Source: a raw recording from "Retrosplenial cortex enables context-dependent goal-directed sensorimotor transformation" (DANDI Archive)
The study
Thirsty head-fixed mice learn to lick for water within 1 s of a 3 ms single-whisker deflection, but only during one of two background noises, which alternate every 20 trials; licking after a 10 ms tone is always rewarded. The authors ask how context changes cortical activity flow from sensation to movement.

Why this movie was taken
It is one of many sessions, from the calcium-insensitive control group. Awake female mouse PB193 (C57BL/6 in the file; line inferred) carries GFP, so changes reflect blood, movement or stray light, not calcium. One widefield panel shows left dorsal cortex through the skull; anterior right, lateral up, midline along the bottom; the top right corner is outside the brain. Grey is dF/F minus each pixel's 25th percentile in the clip, -2.2% (black) to +11.1% (white). 200 frames cover 0 to 29.85 s, each averaging 15 raw frames at 100 Hz (0.15 s). Pixels 27.8 µm; enlarged 2x. Brown noise (whisker not rewarded). Events: whisker deflection 2.9 s; no-stimulus trials 19.7 and 27.6 s; no lick response in any. Other movements are not listed. No haemodynamic, motion or bleaching correction was applied here; single cells are not resolved. Approximate atlas positions (x from left, y from top, %): whisker S1 (36,42), whisker S2 (34,26), whisker M1/M2 (70,81), retrosplenial (43,90).

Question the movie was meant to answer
Without a calcium signal, does brightness change over the cortex, where and when, and does any change line up with the listed events?

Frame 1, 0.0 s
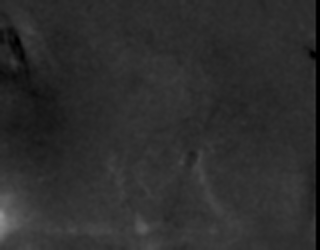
The left dorsal cortex of this awake mouse is seen through the skull, carrying GFP whose glow does not depend on calcium. Neurons may therefore fire without brightening the fluorophore. Blood can still alter the signal, because haemoglobin absorbs both excitation and emitted light: in other cortical imaging, dilating arterioles and rising blood volume darken the tissue, and less blood brightens it. Whisker input normally travels through brainstem and thalamus to whisker S1, then S2 and motor cortex, and active tissue draws extra blood about a second or more later. The coming deflection, unrewarded in brown noise, tests whether this or a movement produces a signal that could pass for calcium.

For now the cortex sits close to its low baseline, with whisker S1, S2 and M1/M2 nearly uniform and none standing out. Departures follow vessels and edges: a thin curved branch runs toward the midline behind whisker M1/M2, and a faint band lies along the midline, probably the sagittal sinus. The posterior midline corner is several percent above baseline, while the posterior lateral edge is below it. Local blood volume, small brain shifts or stray light could each explain these, and one frame cannot separate them.

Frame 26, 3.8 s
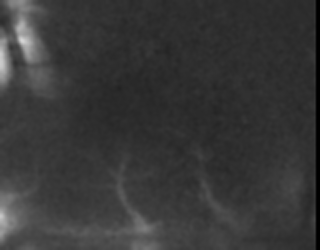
The mouse probably moved around the time of the whisker deflection, shifting the brain slightly under the skull. Beforehand, the medial branches, probably veins, dip with the sinus band and posterior midline corner by up to about 1% every 0.6 s, which lateral cortex barely follows. Breathing could pulse these veins; heartbeat, 7 to 13 Hz in habituated mice (PMC6893036), could alias to this rate. A diffuse patch medial to whisker S1 also rises and fades while anterior cortex dims, so slow, probably vascular fluctuations occur spontaneously.

In the 0.15 s containing the deflection, whisker S1, S2, tongue/jaw S1 and M1/M2 all brighten by 0.3 to 0.5%, no more than in a step at 0.3 s without an event. The posterior lateral edge starts to brighten at 3.0 s, thin vessel outlines cross lateral cortex at 3.15 s, and at 3.3 s the retrosplenial branch gains about 2% in one step, with the other medial branch and sinus band joining. Only the lateral outlines have faded by 3.8 s. Such jumps are too abrupt for arterioles, so displacement, stray light or sudden venous emptying explains them better. A whisker reflex or startle could be the trigger, but one trial cannot exclude coincidence. Neither S1 nor S2 brightens focally, as expected without a calcium reporter.

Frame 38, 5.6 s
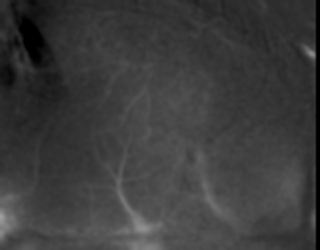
The mouse probably moves again at 5.4 to 5.6 s, with no listed event near it. The streaks at the posterior lateral edge weaken from 3.8 s, are nearly gone by 5.3 s, flash bright at 5.4 s, then flip to below -2.2% at 5.6 s. Fine vessel outlines sharpen across lateral cortex in the same two steps, and a bright spot just outside the brain, at its anterior lateral margin, has appeared by 5.3 s. Sharp outlines together with reversing edges fit the brain shifting under the skull better than blood flow. This second episode, 2.5 s after the deflection, shows that such signals need no whisker stimulus.

A slower change also builds from about 4.3 s, before that shift: cortex anterior and medial to whisker S1, reaching tongue/jaw S1, brightens diffusely by 1 to 2%, while whisker S1 and S2 gain just under 1%. Blood volume there is probably falling, though focus or stray light could contribute. The patch is not centred on whisker S1, and extra blood drawn by active tissue should darken it, so a local whisker-evoked blood response explains it poorly. The medial branches remain bright, with finer tributaries now visible, partly because of the shift.

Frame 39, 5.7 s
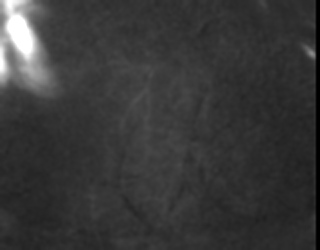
The mouse is probably still moving, with the brain shifting again under the skull within one 0.15 s frame. The posterior lateral edge jumps from below -2.2% to above +11.1%, while the two medial branches lose their bright outlines, leaving thin dark traces along part of their courses. The sinus band and posterior midline corner fade with them, yet the spot at the anterior lateral edge persists. Venous blood volume normally changes over a second or more, so displacement probably contributed much more to the branches' brightness than I suggested at 3.8 s.

The lateral streaks were bright alongside bright branches at 3.8 s but now return without them, so the brain is not simply sliding back along one path; tilt, focus or stray light may add to the shift. The diffuse brightening anterior to whisker S1 also weakens in this step, making falling blood volume a less secure explanation. Whisker S1 and S2 show no focal response, and no listed event is near.

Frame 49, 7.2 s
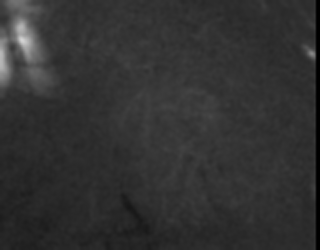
The brain is probably settling after the 5.6 to 5.7 s shift, but it has not come to rest. The posterior lateral streaks fade over about a second, far more slowly than they appeared, and partly rebrighten by 7.2 s, while the spot beyond the anterior lateral margin persists.

The dark stretch of the medial branch at retrosplenial cortex thins, sharpens, blurs by 6.9 s and is crisp again at 7.05 to 7.2 s. A vein would hardly empty and refill that fast through a change in tone. Its darkest moments, near 6.4 and 7.1 s, are spaced much like the 0.6 s dips before the deflection, so breathing or heartbeat, through small displacement or pressure changes, is the likeliest driver.

Diffuse brightness also moves: the patch anterior to whisker S1 fades, and frontal cortex becomes relatively brighter by 6.9 s as posterior cortex dims. A weak patch anterior to whisker S1 is back at 7.2 s. That last change is only about 0.3 to 0.5%, arriving largely in one 0.15 s step shared with whisker S1 and S2, so a small shift explains it better than arteriolar tone, though blood volume may add a slower part. No area responds focally, and no listed event falls here.

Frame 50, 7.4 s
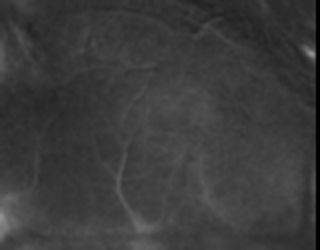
The mouse probably moves again, and its brain shifts or tilts within 0.15 s, ending the settling seen at 7.2 s. In other head-fixed mice, locomotion onset and jaw movements such as chewing or licking are among the strongest drivers of brain movement relative to the skull (PMC12119086). The lateral streaks collapse just as the posterior midline corner brightens and vessels appear across most of the cortex. Fine light and dark lines side by side at the anterior lateral margin fit a sideways shift.

The medial branch lateral to retrosplenial cortex flips from dark to bright, joined by its tributaries and the branch behind whisker M1/M2. Because these vessels brighten along much of their length despite running in different directions, a change in focus or tilt probably adds to the sliding. Rapid squeezing of blood from veins remains possible. Diffuse brightening of roughly 1% in frontal cortex could be mistaken for motor activity, yet this reporter ignores calcium and no listed event is near. A vessel crosses near whisker S2, but neither S2 nor S1 brightens as an area beyond the general rise of about 0.5%.

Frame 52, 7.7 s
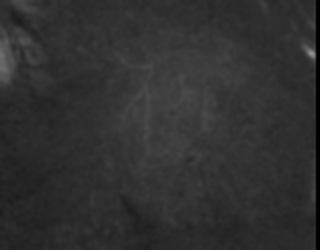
The brain probably shifts back under the skull after the 7.4 s movement, but not all at once. The posterior lateral streaks return first, at 7.5 s, while the medial branch lateral to retrosplenial cortex and the posterior midline corner are still bright, though fading. By 7.7 s the branch outline has gone, leaving a short dark stretch near the midline, and the corner has collapsed as the streaks partly fade. The lateral edge therefore does not simply trade brightness with the corner, as 7.4 s suggested; it probably has its own source, such as stray light or separately moving tissue.

The branch stayed bright for only about 0.3 s, which weakens the idea of blood being squeezed from veins. Fine lines now stand out anterior to whisker S1. They trace the branching vessel already faintly bright at 5.7 to 6.2 s, separate from the medial veins, and lack a dark partner, so slightly less blood in it is as likely as a new position or focus. Much of the frontal brightening vanishes within one step, too fast for a typical arteriolar response, while tongue/jaw S1 keeps about 1%. Whisker S1 and S2 show no focal response, and no listed event is near.

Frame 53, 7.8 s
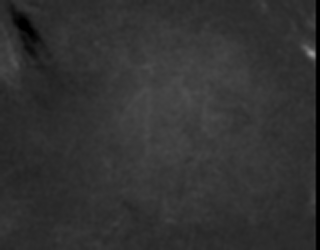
The brain is probably still settling after the 7.4 s movement, while the posterior lateral edge goes through another abrupt change of its own. Within 0.15 s, the bright streaks there fade and a narrow oblique strip falls below -2.2%, deepening a dark line already present at 7.7 s and overtaking the brighter patches beside it. Arterioles typically dilate too slowly to produce so sharp a loss of light, so a moving tissue boundary or large vessel, or a shadow or reflection at the edge of the preparation, is more likely.

Elsewhere the vessels fade toward the background: the fine outlines anterior to whisker S1 soften, and the dark stretch near the midline weakens, as expected if position or focus is returning toward baseline. Because the edge changes strongly while these vessels calm, it supports the separate source proposed at 7.7 s. The central cortex keeps a weak diffuse brightness, but whisker S1 and S2 show no focal response and no listed event is near.

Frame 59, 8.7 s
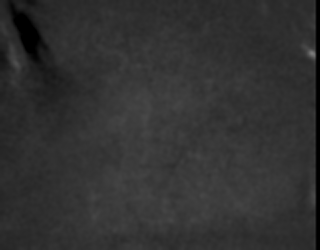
The brain is probably still settling or drifting after the 7.4 s movement, and the posterior lateral edge now changes more gradually. The strip that darkened abruptly at 7.8 s widens and lengthens until about 8.4 to 8.6 s, then retreats slightly, while a weak shadow spreads from its tip into neighbouring cortex. The bright streak persists alongside, and by 8.4 s a second dark patch flanks it; paired light and dark suit a displaced boundary or vessel. Rising blood volume could add to the diffuse shadow, since this pace is less prohibitive than the 7.8 s jump.

The dark stretch near the midline returns at 8.2 to 8.4 s with another thin line anterior to it, but vanishes by 8.6 s while the strip stays dark. This blink comes about 0.6 s after the last one and has the pace of the breathing-like or heartbeat-like ripple in the medial veins, so it need not mean that the brain moved again; the edge follows its own course. Weak diffuse brightness moves from central toward medial cortex, including the whisker M1/M2 area, without outlining it. S1 and S2 show no focal response, and no listed event is near.

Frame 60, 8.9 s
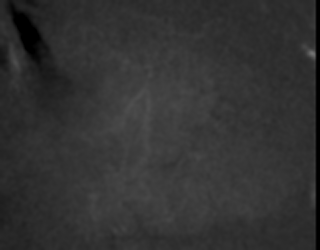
A branching surface vessel just anterior to whisker S1 is gradually growing brighter, probably because it is losing blood, as an arteriole would when it constricts. Two thin lines meet at a fork: one runs almost straight toward the midline, following a trace already faint at 8.7 s, and the other bends back past the medial side of whisker S1. Brightness along the fork has climbed since about 8.6 s by roughly 0.3 to 0.4% in each 0.15 s step, most of it shared by the surrounding cortex, and the vessel itself now stands out a little more. Both arms gain along their length despite their different directions.

The posterior lateral dark strip only narrows slightly, and the short dark stretch nearer the midline barely changes, so this is no repeat of the 7.4 s movement. A change in focus or tilt could still sharpen the lines, but the even pace favours a fall in blood volume over another shift. The lines trace a vessel rather than fill whisker S1, and no listed event is near.

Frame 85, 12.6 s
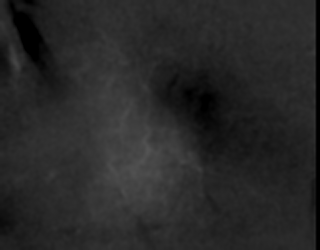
Blood volume probably now changes region by region, at a pace that suits vessels better than the earlier jumps. Cortex brightens broadly until about 9.6 s, reaching roughly +2%, as if blood content had fallen, and the forked vessel brightens with it before fading. A dark focus then appears at the anterior side of whisker S1 by 10.1 s, spreads by 10.8 s as medial cortex also dims, and is largely gone by 11.4 s. Tongue/jaw S1, farther anterior, is among the brightest cortex at 10.1 s, falls with the rest by 10.9 s, then dims alone from 11.4 s to about -2% by 12.6 s, while cortex medial to whisker S1 stays bright.

Arteriolar dilation, as follows local activity or arousal in other awake mice, could produce these patches, and small fidgets there drive much of the spontaneous vascular signal (PMC8802326). The whisker deflection is too remote. One step does not fit vessels: at 11.2 s whisker S1, S2 and tongue/jaw S1 regain about 0.7% within 0.15 s, so a brain shift probably contributed to that recovery. The posterior lateral dark strip persists throughout. No listed event is near.

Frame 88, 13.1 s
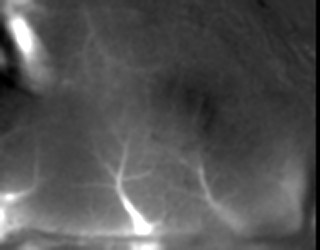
The mouse probably makes another, larger movement, and its surface veins lose blood as the brain shifts. Little changes until 12.8 s. By 12.9 s the medial branch at retrosplenial cortex, the vessel beside whisker M1/M2 and the sinus band brighten together, and by 13.1 s the first exceeds +11.1% at its midline end. The trunks brighten across their width, most strongly toward the sinus, with few paired dark edges, so venous emptying deserves more weight than I gave it at 7.7 s. In other awake mice, veins draining into the sagittal sinus lose haemoglobin early after locomotion begins, before arteries gain it (PMC11931294). Focus or tilt could still contribute, and added stray light would also raise dark vessels most in proportion. The posterior lateral strip's flip from dark to very bright shows that the edge changes too.

The dark patch at tongue/jaw S1 survives, lifted by about 1.4%, so its slower, probably vascular cause is separate. Whisker S1 and S2 rise by 1 to 2% with the cortex around them, without a focus. Yet at the retrosplenial and whisker M1/M2 positions, vein signal could pass for activity, with no listed event near.

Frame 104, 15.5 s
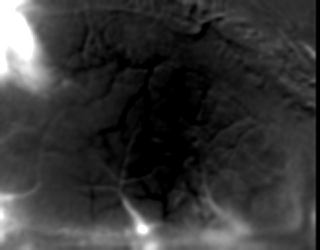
The mouse's movement is probably followed by arteriolar dilation, bringing blood into cortex anterior and medial to whisker S1. The medial veins and sinus band brighten further until about 13.7 s, when the sinus band is 9% above baseline, then lose more than half of that by 15.5 s, unevenly, as if refilling. A separate branching network starts to darken between them near 13.5 s, about half a second after the veins brightened. Its branches closer to whisker S1 and S2, including the fork that brightened near 9 s, follow from about 14 s and deepen through 15.2 s. By 15.5 s the tissue between branches falls below -2.2%, so its full depth is hidden. Opposite changes in neighbouring vessels, spreading over a second or more, fit dilating arterioles better than displacement, although paired edges in lateral cortex show shifts at 14.3 and 15.5 s.

The patch probably includes limb somatosensory cortex, so movement-related activity or arousal could drive it. Dark vessels reach whisker S1 and S2, but part of the dimming there is not vascular: both gain about 1.5% as a huge dark area leaves the posterior lateral edge at 14.5 to 14.9 s, and lose as much in one step when it returns at 15.2 s. It surrounds a stationary bright spot. I therefore overrated displaced tissue at that edge; a moving shadow or reflection, perhaps from the ear, is likelier. No listed event is near.

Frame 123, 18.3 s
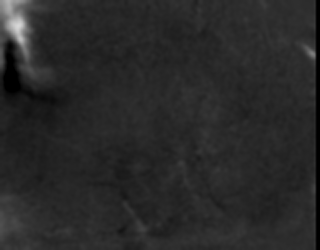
Arterioles in cortex anterior and medial to whisker S1 probably constrict back toward resting diameter, ending the dilation that followed the 13 s movement. Their dark network fades over about two seconds: the outer, lateral branches and surrounding tissue recover first, the core shrinks medially, and by 17.9 s only a faint diffuse shadow remains, as if the capillary bed clears after its supply vessels. The ordered, gradual recovery supports a vascular cause over displacement.

The medial veins and sinus band lose brightness more slowly, the sinus band falling from about 4% at 15.5 s to under 2% by 17.9 s, consistent with the gradual refilling suggested earlier. Then, in the single 0.15 s step at 18.1 s, veins, sinus band and frontal cortex all drop, and the retrosplenial branch and its tributaries appear dark along their length before fading somewhat by 18.3 s. Whisker S1 and S2 lose about 0.5% in the same step. Just afterwards the posterior lateral edge partly flips to dark; the bright spot beyond the anterior lateral margin has returned. The mouse probably relaxes a held posture, letting the brain shift back and the last of the blood return to the veins. S1 and S2 end near baseline without a focal response, and no listed event is near.

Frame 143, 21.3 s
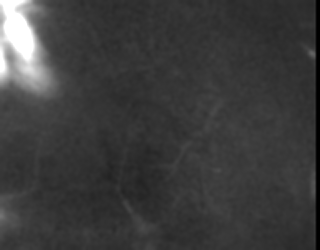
The mouse probably moves again shortly after the no-stimulus trial, and cortical blood content then falls briefly. The medial branches, partly dark at 18.8 s, fade, and nothing clear changes by 19.8 s. At 19.95 s, about 0.25 s after the listed time, the medial branches flip to bright, fine outlines appear and the whole cortex gains roughly 0.5%; the posterior lateral edge loses most of its brightness by 20.1 s. At 20.25 s the branches and sinus band are sharply dark instead, then bright again by 20.55 s. Such rapid reversals fit a shifting brain better than veins filling and emptying.

Cortex around and lateral to whisker S1 gains about 1.1% in only 0.3 s, reaching roughly +2% at 20.6 to 20.7 s, with lateral vessels standing out brighter still. It holds for about half a second and most of it is lost by 21.3 s. The rise is too quick for arterioles alone, so focus or tilt probably contributes; the anterior lateral corner barely joins in, which argues against a uniform lamp change. No whisker stimulus drove any of this, yet it includes S1 and S2 and could pass for widespread activity in a calcium mouse. A movement the mouse timed to the trial, or coincidence, would look the same here. A mild dark patch medial and anterior to whisker S1 remains, possibly renewed dilation.

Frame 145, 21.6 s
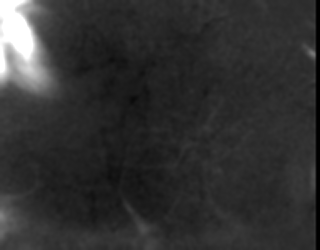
The mouse probably twitches briefly, shifting the brain and perhaps pressing blood from its medial veins before both recover. At 21.5 s the retrosplenial branch and its tributaries, the branch beside whisker M1/M2, the sinus band and the posterior midline corner brighten together, and by 21.6 s most of that gain is gone. The posterior lateral edge flips dark and regains nearly its original bright shape in the same two steps. A quick there-and-back movement fits this better than vascular tone; the edge may have its own optical source, but here probably shares the trigger.

Much of the cortex does not recover with the veins: it ends roughly 1% dimmer, continuing a fall under way since about 21.1 s, with fine dark, vessel-like segments near whisker S1 and S2. Arterioles may be dilating after the movement around 20.0 to 20.6 s, as they did about a second after the one at 13 s, though residual displacement could produce the same traces. Neither area responds as a whole, and no listed event is near.

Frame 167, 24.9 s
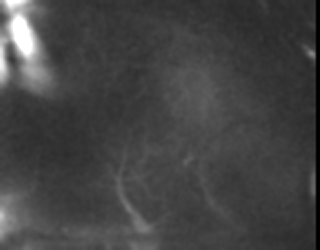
Arterioles anterior and medial to whisker S1 probably constrict here, letting blood drain from the tissue. The dark traces near S1 and S2 are still strong at 21.8 s, when the retrosplenial trunk also turns dark as if refilled; a shadow concentrates in posteromedial cortex by 22.2 s and eases by 22.6 s, so the dilation I suspected stayed weak and brief. From about 22.5 to 23.9 s a branching network and its surrounding tissue brighten by more than 2%. This is much the same territory, and much the same network, that darkened after 14 s. The slow reversal suits spontaneous vasomotion or undershoot after dilation, though in awake mice much apparent vasomotion follows small body movements (PMC8802326).

Brightness then concentrates in tongue/jaw S1, which reaches +2.7% by 24.8 s. A probable movement intervenes: at 24.8 s fine outlines cross lateral cortex, and the retrosplenial branch with its tributaries, the branch beside whisker M1/M2, the sinus band and the posterior midline corner brighten in one step. By 24.9 s the network has largely faded. The posterior lateral edge barely changes, so venous emptying or focus fits better than a large shift. Tongue/jaw S1 stays bright, but whisker S1 and S2 show no focal brightening and no listed event is near.

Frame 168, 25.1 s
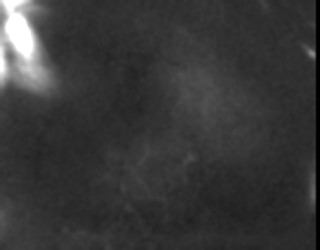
The mouse probably ends the brief movement suspected at 24.9 s, so its medial veins refill or return to their former position and focus. Within 0.15 s the retrosplenial trunk loses nearly all its brightness, and the branch beside whisker M1/M2, the sinus band and the posterior midline corner fade with it. Such a fast joint loss fits a mechanical release better than vascular tone, but cannot separate refilling from displacement. The posterior lateral streak stays bright and its medial end strengthens slightly, so the edge again does not simply follow the veins.

Fine segments lateral to the vanished trunk remain faintly bright. Some of what I called its tributaries at 24.9 s may therefore belong to the constricting arteriolar network, which had not faded completely. Tongue/jaw S1 also stays bright after losing about 0.8% with the rest of the cortex, consistent with a slower fall in blood volume. The anterior side of whisker S1, by contrast, now looks darker than its surroundings, perhaps an early local dilation. Neither S1 nor S2 brightens, and no listed event is near.

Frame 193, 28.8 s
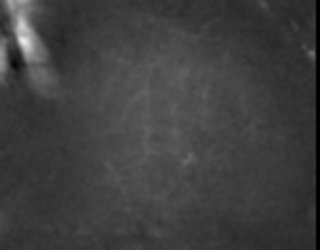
Cortical blood content probably rises and then falls region by region here, interrupted by another brief movement. By 25.4 to 25.6 s the retrosplenial branch and the one beside whisker M1/M2 are dark along their lengths with little paired brightness, which favours refilling over simple displacement at 25.1 s. At the same time dark vessels and a dark focus occupy the anterior side of whisker S1 and reach toward S2, about 2.5% below 24.6 s, then clear by 26.3 s; this suits a short arteriolar dilation. At 26.6 s veins, fine outlines and the posterior lateral edge brighten together and largely settle within 0.6 s, as in earlier movements. Tongue/jaw S1, bright until then, loses about 1.6% and holds a weak shadow by 27.2 s, perhaps dilation in turn.

Whisker S1 and S2 are already about 1% bright at 27.6 s. In the next 0.15 s, cortex including tongue/jaw S1 gains about 0.5%, too fast for vessels; the brightening then spreads medially and anteriorly and reaches nearly +2% by 28.7 s, fine arteriole-like vessels brighter still. That slower growth suits constriction. The posterior lateral streak dims meanwhile, so stray light there does not explain it.

The no-stimulus trial at 27.6 s thus again precedes widespread brightening, as at 19.7 s. No whisker input drove it, and two cases cannot exclude coincidence, but calcium imaging could mistake it for activity in S1 and S2.

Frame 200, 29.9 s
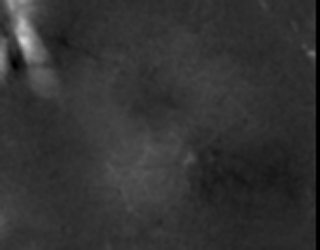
Arterioles in frontal and central cortex probably begin to dilate, so the widespread brightening at 28.8 s breaks up region by region. From 29.1 s frontal cortex darkens by roughly 1.5% through 29.9 s, ending with fine dark branches inside the patch. A second dark focus forms between whisker S1 and tongue/jaw S1, while cortex between S1 and the midline stays bright. A thin dark line near whisker M1/M2 at 29.1 s is probably only the medial vein in one of its regular 0.6 s dips, since it has gone in the next step. The veins are otherwise quiet and the posterior lateral streak nearly constant, which favours blood over a large brain shift. Beside that edge a branching dark line strengthens steadily, and could be another dilating vessel.

The dimming begins about 1.5 s after the no-stimulus trial, so no whisker input drove it; movement or spontaneous vasomotion could have. It touches the whisker M1/M2 area, and whisker S1 and S2 lose about 1% with it, most at the anterior margin of S1, but neither lights up or dims as a separate area. Across the movie, changes of this size occur without calcium, and most have no listed event near them.

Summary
The cortex carries calcium-insensitive GFP, so its brightness follows haemoglobin absorption, brain position and stray light rather than calcium. The mouse probably moved repeatedly. Vessel outlines, medial veins and edges changed within 0.15 to 0.3 s near 3.1, 5.5, 7.4, 12.9, 18.1, 20.0 to 20.6, 21.5, 24.8 and 26.6 s, as expected if the brain shifts or tilts under the skull and veins briefly empty. Between movements the medial veins and sinus band also rippled about every 0.6 s, probably from breathing or aliased heartbeat.

Slower regional changes suit blood volume. Tongue/jaw S1 darkened to about -2% by 12.6 s. A probable larger movement at 12.9 s then brightened the medial veins and sinus band, as if blood left them. A branching network, probably dilating arterioles, darkened from about 13.5 s, extended laterally to 15.5 s and recovered by about 18 s. Much the same network brightened at 22.5 to 24 s, suggesting constriction. The anterior side of whisker S1 darkened briefly near 10.5 and 25.5 s. Widespread brightening peaked near 9.6, 20.6 and 28.7 s, and frontal and central cortex dimmed by 29.9 s. The posterior lateral edge often changed independently, probably from stray light or a moving shadow.

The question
The movie answers this partly. Brightness clearly changes without calcium, commonly by 1 to 2% in tissue and up to 9% or more in medial veins and edges: compare 0.0 s with vessels at 7.4 s and patches at 12.6 and 29.9 s. After the deflection at 2.9 s, cortex rose by a nearly uniform 0.5%, vessel outlines and edges jumped from 3.0 to 3.3 s, and neither S1 nor S2 responded focally. In a calcium-imaged mouse from the same dataset, whisker S1 rose by 3 to 4% within 0.3 s of an unrewarded deflection. Vessel and edge changes began 0.25 s after the no-stimulus trial at 19.7 s, and a 0.5% step followed the one at 27.6 s; both led to broad brightening near +2%. Yet abrupt whole-frame changes at least as large as these fill about half of all 0.6 s windows in this clip, so coincidence is likely enough. The largest changes, 12.6 to 15.5 s, had no event nearby. One deflection and unrecorded movements cannot establish event-locking.

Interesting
1. Medial veins brightened at 12.9 s, about half a second before the arteriole-like network began to darken. In other awake mice, veins draining to the sagittal sinus lose haemoglobin early in locomotion, before arteries gain it (PMC11931294). Movement could empty veins mechanically or through pressure, making room for dilation. Confidence is good for the order here, low for the cause. Body video, intracranial pressure and two-photon vessel diameters would test it.

2. Cortex anterior and medial to whisker S1 darkened after 14 s and brightened near 24 s along the same branches; a similar patch darkened in another recording of this mouse. It may be a limb somatosensory territory whose arterioles dilate and constrict together, separate from tongue/jaw S1. Confidence is moderate for blood, low for identity. Paw stimulation mapping and haemoglobin-sensitive reflectance at two wavelengths would test it.

3. Both no-stimulus trials preceded widespread brightening, each larger than after roughly nine in ten other moments of the clip. Trial timing might alter arousal, posture or vascular tone, but the one no-stimulus trial in a second GFP mouse showed no such rise. Confidence is low. Averaging many trials at jittered times, alongside pupil and movement recording, would separate anticipation from coincidence.

